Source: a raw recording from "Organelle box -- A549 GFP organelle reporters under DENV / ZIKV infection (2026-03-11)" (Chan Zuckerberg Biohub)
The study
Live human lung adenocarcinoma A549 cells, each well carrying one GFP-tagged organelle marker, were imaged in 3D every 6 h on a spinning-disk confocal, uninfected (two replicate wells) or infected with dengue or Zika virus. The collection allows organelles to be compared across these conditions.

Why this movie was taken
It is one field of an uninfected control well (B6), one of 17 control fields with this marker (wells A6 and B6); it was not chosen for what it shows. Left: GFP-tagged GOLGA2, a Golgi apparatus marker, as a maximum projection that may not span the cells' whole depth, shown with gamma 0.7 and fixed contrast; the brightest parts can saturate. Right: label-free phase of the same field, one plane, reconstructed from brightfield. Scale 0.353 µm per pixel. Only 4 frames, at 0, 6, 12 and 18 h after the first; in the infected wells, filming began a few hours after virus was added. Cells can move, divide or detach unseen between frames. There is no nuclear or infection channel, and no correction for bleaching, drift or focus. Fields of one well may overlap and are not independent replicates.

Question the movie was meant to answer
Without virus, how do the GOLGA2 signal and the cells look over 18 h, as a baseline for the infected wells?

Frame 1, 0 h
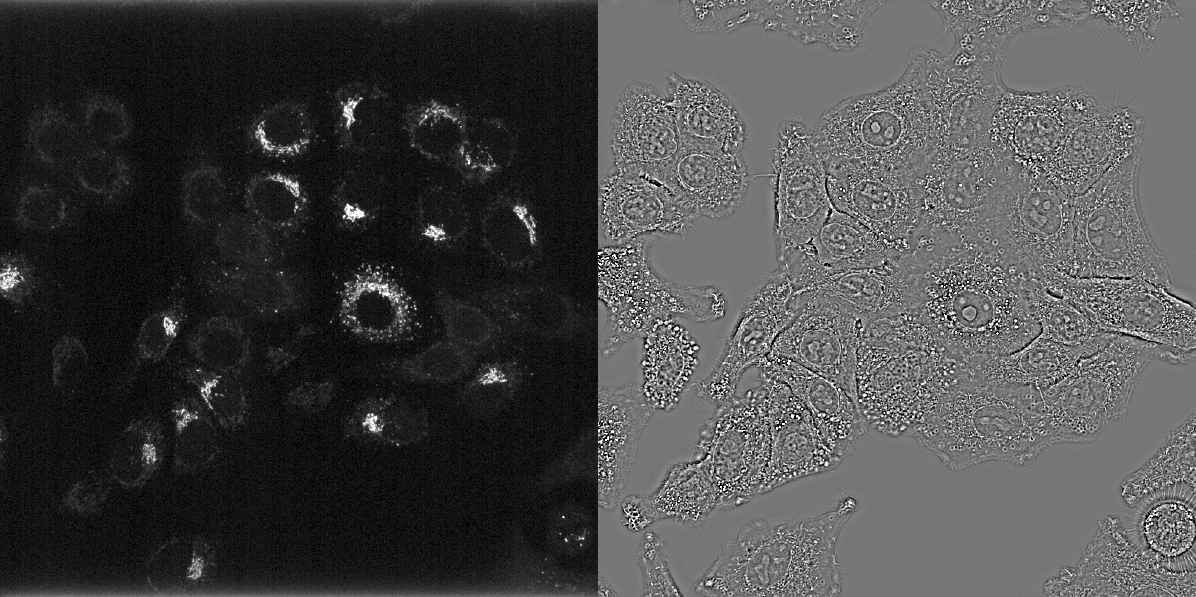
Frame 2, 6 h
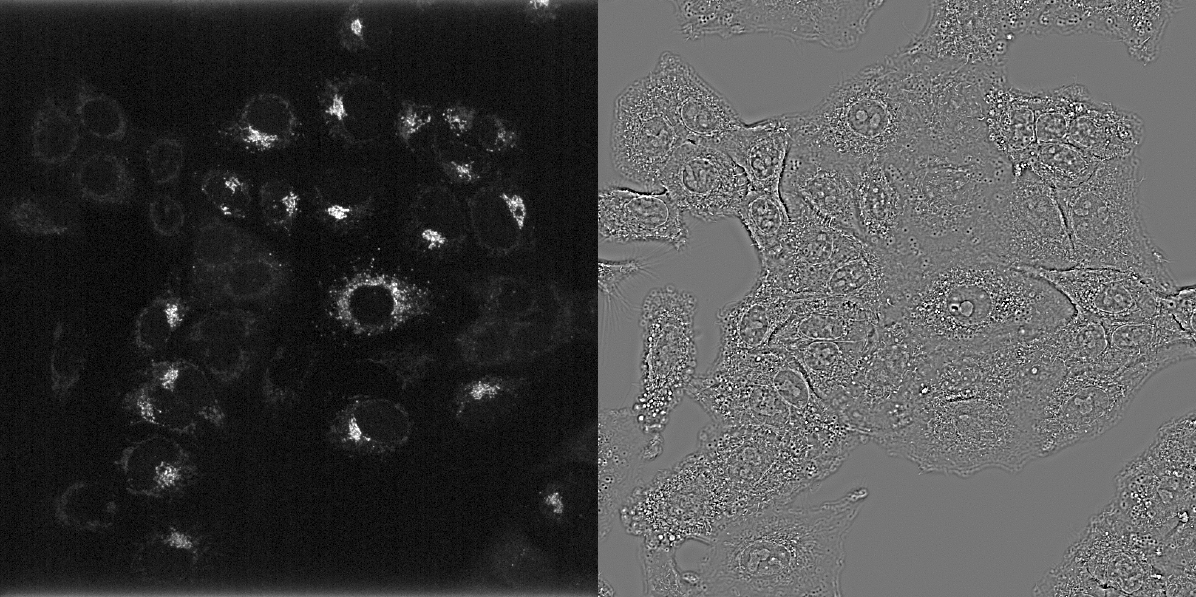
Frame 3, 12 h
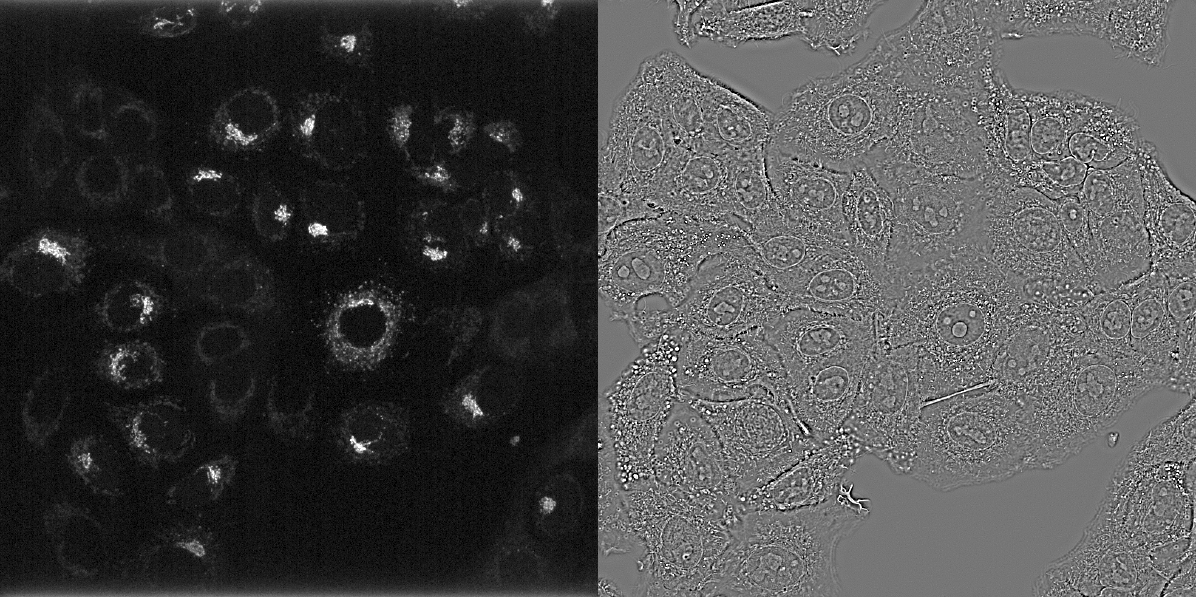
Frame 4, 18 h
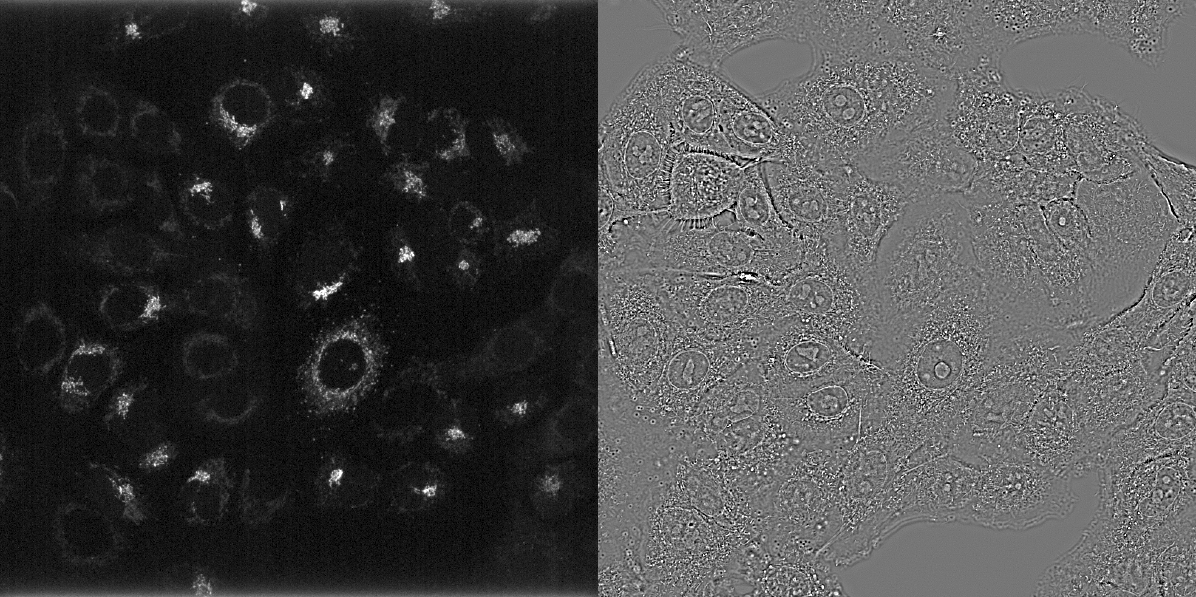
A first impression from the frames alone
Faint cells carry a perinuclear rim rather than a dim copy of the Golgi cluster. If these cells simply made less tagged GOLGA2, a dim compact cluster on one side of the nucleus would be expected. Many instead show a smooth ring or cup around the nucleus with no clear one-sided maximum, especially sharp in two cells at 12-18 h. The signal could be perinuclear autofluorescence in cells that have lost or silenced the tag, mislocalised tagged protein on the nuclear envelope or ER, or Golgi outside the projection. If it is background, these cells are non-expressing and should not enter the baseline as cells with a diffuse Golgi, which matters when scoring infected wells.

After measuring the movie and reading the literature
Faint cells show mostly background, not dim Golgi
Many control cells show only a faint glow around the nucleus, close to the glow on the Golgi-free side of bright cells, so most probably have little or no visible tagged protein rather than a scattered Golgi, though untagged cells are needed to prove it.

The test that would settle this, untagged A549 cells at the same settings or a second Golgi stain, is not in the collection. What follows is therefore indirect.

In this uninfected well some cells carry a bright one-sided Golgi, while others show only a faint halo round the nucleus. The halo is real and mostly even. Across six movies 59 of 61 hand-picked faint cell-frames have a brightest sector no more than twice the median, against 44 of 45 bright cell-frames above three times. It is not perfectly smooth: noise alone would give 1.07 where the main movie gives 1.41, and 13 of 61 are cups above 1.6. Any one-sided excess is at most 9.9% of that in bright cells.

Bright cells have a similar glow on the side away from the Golgi: 7.5, against 8.2 in faint cells measured the same way (pooled P=0.14). The main movie has 0 of 25 faint cell-frames outside the bright range. But 7 of 61 overall are above it, including 4 of 4 in the dengue movie, where only two bright cells were measured. Background therefore explains most of the signal in most cells, not demonstrably all of it in every cell. The shell is usually about 2.5 µm thick, wider than a simulated line, though some stretches are thin.

The faint class appears in all five other movies opened, two of them in the second uninfected well, so infection is not needed. I first thought faint cells clustered as clones. With neighbours far enough apart to avoid split cells, only 2 of 6 movies support this and the main movie does not. The left island does stay faint for 18 h.

Maximum projection could thicken the halo, lift the background and hide a Golgi outside its depth; it affects both classes, but only full stacks could measure this. Display gamma was undone, and saturation and edge glow do not explain the rims.

I put about 70% on shared background with little or no visible tag. Seen: an even rim near the bright-cell floor. Untested: flavin origin, and whether the tag was lost, silenced or never present. The nearest paper opened, PMC3471854, already warns of mitochondrial autofluorescence in GFP filters; GM130-null RPE-1 cells keep a mostly intact Golgi (PMC6464164), so loss of signal is not loss of Golgi. The only addition is practical: near-floor cells should be flagged, and checked against untagged cells, before Golgi dispersal is scored. Dim punctate cells are a separate, uncounted class.

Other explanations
1. Weak mislocalised tagged protein on ER or nuclear envelope, about 10%. For: rim shape, thin wedges, 7 of 61 above the bright floor. Against: shell usually broader than a simulated line; similar floor in bright cells. Needs antibody or untagged control.
2. Background from an untargeted or split tag, about 8%. For: reported for GFP1-10 cells (PMC5575300). Against: nuclei darker than ring (3.1 vs 8.2). Tag design not stated.
3. Very weak normal Golgi (below about 10% of usual) over background, about 7%. For: 13 of 61 are cups; excess median 3.6% exceeds noise. Against: even background can also be uneven in shape. A dim copy of the whole bright cell is rejected (ratio 11.9).
4. Golgi outside the projection, about 3%. For: projected depth unknown. Against: left island stays faint over 18 h beside bright cells. Not testable without stacks.
5. Truly dispersed Golgi, about 2% for the smooth faint class. Against: the dispersed cell is about six times brighter (mean about 47). Dim punctate cells in checks were not counted and may be real weak or dispersed Golgi.
6. Noise, saturation or edge glow as the source: excluded.

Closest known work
Nearest: PMC3471854 (passages opened), mitochondrial autofluorescence in GFP filters mistaken for label, and the need for unlabelled controls; cites mammalian precedents. Same kind of artefact; Leishmania, no Golgi tag. Left as new: only the dataset-specific caution for these GOLGA2 wells.
PMC9445497 (passages opened): autofluorescence excluded from nuclei obscures weak tags; C. elegans.
PMC5575300 (passages opened): background of GFP1-10-expressing cells; other cell lines, no ring analysis.
PMC11037917 (passages opened): edited iPSC clones have diverse genotypes; not A549.
PMC10636189 (passages opened): cytoplasmic punctate flavoprotein autofluorescence in human oral cells; not A549.
PMC6464164 (passages opened): GM130-null RPE-1 cells keep a mostly intact Golgi.
PMC6972958 (abstract only): stress-driven GM130 degradation with dispersal.

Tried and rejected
- Dim copy of a whole bright cell: rejected, but a cluster under about 10-20% of normal added to background is not reliably detected by shape alone.
- Perfectly uniform ring: rejected; noise gives 1.07, observed 1.41.
- Thin nuclear-envelope line as the general case: 4 px simulated vs 7 px observed; thin wedges remain.
- Floor scaling with Golgi brightness: none, n=20, low power.
- Clonal clustering: withdrawn as general; holds in 2 of 6 movies at 50-90 px and in 2 of 6 at 60-110 px.
- Exact faint fraction: unreliable segmentation.
- Inheritance through division: only suggested by faint pairs across 6 h gaps.
- PMC6381972 not in the open collection; no A549 GFP-channel autofluorescence image found.

